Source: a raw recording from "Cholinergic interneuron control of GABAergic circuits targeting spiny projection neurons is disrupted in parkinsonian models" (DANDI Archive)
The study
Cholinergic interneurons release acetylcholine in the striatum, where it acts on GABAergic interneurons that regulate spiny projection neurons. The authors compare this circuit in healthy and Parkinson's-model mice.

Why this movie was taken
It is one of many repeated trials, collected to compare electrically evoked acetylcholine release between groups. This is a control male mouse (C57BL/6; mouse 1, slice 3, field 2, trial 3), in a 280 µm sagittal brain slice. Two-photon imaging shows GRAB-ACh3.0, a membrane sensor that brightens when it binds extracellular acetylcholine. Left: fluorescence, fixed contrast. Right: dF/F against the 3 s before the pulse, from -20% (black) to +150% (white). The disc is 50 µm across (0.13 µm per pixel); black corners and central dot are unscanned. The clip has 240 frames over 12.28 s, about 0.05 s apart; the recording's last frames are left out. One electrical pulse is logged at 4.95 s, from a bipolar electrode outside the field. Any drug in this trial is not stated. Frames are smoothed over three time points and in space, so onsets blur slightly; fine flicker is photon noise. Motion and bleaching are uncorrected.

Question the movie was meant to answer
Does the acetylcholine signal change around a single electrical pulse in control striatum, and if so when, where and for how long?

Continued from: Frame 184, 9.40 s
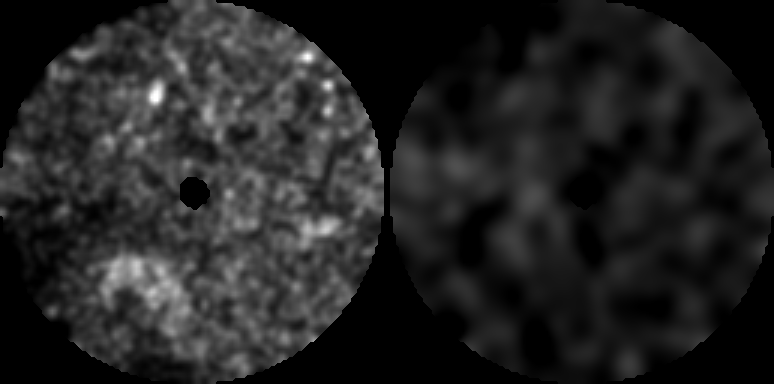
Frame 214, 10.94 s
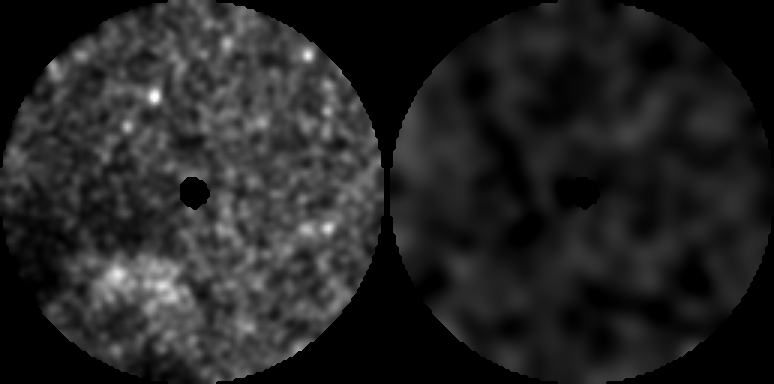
The striatal neuropil stays at rest through 10.94 s, about 6 s after the pulse, with no shared rise in GRAB-ACh3.0. The cholinergic axons therefore show no delayed network-wide discharge. The field average sits about 3-4% below its pre-pulse level, with no step; other control trials drift down at a similar pace, so slow bleaching explains it better than a loss of tone. Resting signal does not show that the axons have regained full release capacity. In other work, muscarinic autoreceptors on cholinergic interneurons restrain further release (PMC6587740), and only another stimulus would test recovery here.

The elongated dip between the centre and the compact spot at 10.94 s is absent at 10.69 s, and the rise at the nearby rim comes and goes, so noise remains likelier than a local pause or release. The row of beads reappears from 10.43 to 10.94 s in its old place. The arched patch also stays put, though its outline and hollow keep varying, which fits noise or slight focus change rather than remodelling.

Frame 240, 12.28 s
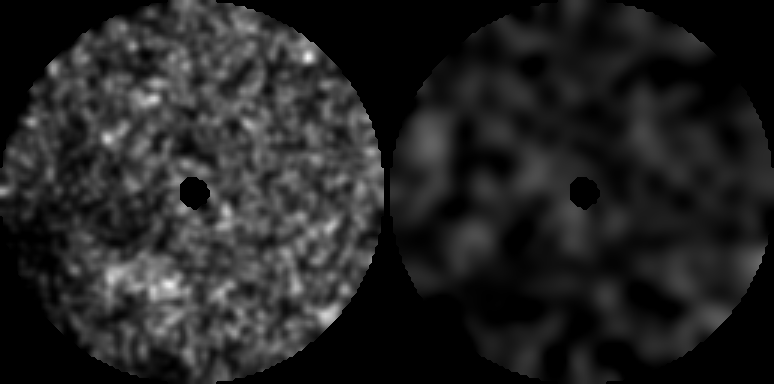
The striatal neuropil remains at rest through 12.28 s, about 7.3 s after the pulse, with no shared GRAB-ACh3.0 rise from another network-wide discharge. The field average has drifted to about 3-6% below its pre-pulse level, at a pace shared with other control trials, so bleaching is likelier than falling tone. The last moment is patchier, with rises near the centre and rim beside dips, but there is no broad response. Temporal smoothing may have fewer time points to average at the clip's end, so noise is the likeliest cause. The arched patch and compact spot also look weaker there, and a small focus change cannot be excluded; neither suggests remodelling.

Across this trial, the pulse was followed by one release episode over most of the field, peaking within about 0.1 s at roughly +56% on average, down to a quarter of that after half a second and near baseline by about 1 s. That fits synchronous release from intermingled cholinergic axons, cleared by acetylcholinesterase and diffusion. The movie does not test those mechanisms directly, and the downstream GABAergic response is not visible here.

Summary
Striatal cholinergic interneurons fill the neuropil with branching axons. Acetylcholine released there can act on GABAergic interneurons, and acetylcholinesterase hydrolyses it quickly. GRAB-ACh3.0 reports the extracellular transmitter.

From 0 to about 4.8 s the tissue rested: small rises and dips kept changing place, with no coordinated release. A broad rise appeared at 4.88–4.93 s, just before the logged 4.95 s pulse, because smoothing blurred its onset. By 4.98–5.04 s acetylcholine had risen across most of the field, to an average of +50–56% and about +70–80% around the centre. This fits many axons firing once together. The signal then fell field-wide, to an average of about +37% at 5.14 s, +25% at 5.24 s and +8% at 5.55 s, and was within noise of baseline by about 5.96 s. Acetylcholinesterase and diffusion probably cleared the transmitter, and sensor unbinding may have added to the tail. No second shared release followed through 12.28 s; the field only dimmed slowly by a few percent, as other control trials do, probably through bleaching.

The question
Yes. The movie clearly shows an acetylcholine signal rising around the pulse. The frames from 4.88 to 5.04 s show the onset and peak, 5.14 to 5.55 s most of the decay, and 5.86 to 6.32 s the return to baseline. The field average peaked about 0.09 s after the pulse, lost half its height in about 0.17 s more, was down to a quarter by half a second and had ended by about 1 s. About nine-tenths of the 50 µm field rose above +20%, with weak responses in the arched patch, its interior and the dim edge area.

Exact latency, release sites and spread are answered only partly. The centre led the rim in both rise and fall, but other control trials show the same order, so this is probably scan timing rather than spread. One control trial, with drug state unstated, cannot show group differences or downstream GABAergic effects.

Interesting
1. The arched patch, roughly 10 µm across, and the dim edge area gained only about 10% at the peak. They could be a cell body and a fibre bundle. The arched patch brightened less than its neighbours in absolute terms too, so autofluorescence diluting dF/F is not enough; sensor held inside the cell, or less acetylcholine arriving, is also needed. I am confident of the weak response but unsure of its cause. Cell-type labels, a z-stack and saturating acetylcholine would test it.

2. The signal faded broadly together, without a front retreating toward a source, which suggests distributed release and hydrolysis. Within that, strong and weak patches kept the same arrangement between moments sharing no smoothed data, so some local differences in response are probably real, and a few patches near the centre and rim stayed bright longer. Confidence is moderate. Partly inhibiting acetylcholinesterase, which prolongs this sensor's signal in striatal slices (PMC13449880), with faster scanning and a separate measure of sensor unbinding, would help.

3. No shared undershoot beyond slow dimming followed the response. The interneurons may not have paused, or tone may be too low to reveal a pause. Confidence is low. Cell-attached recording during the pulse, plus a muscarinic antagonist that blocks the sensor to define its acetylcholine-free floor, would separate these.

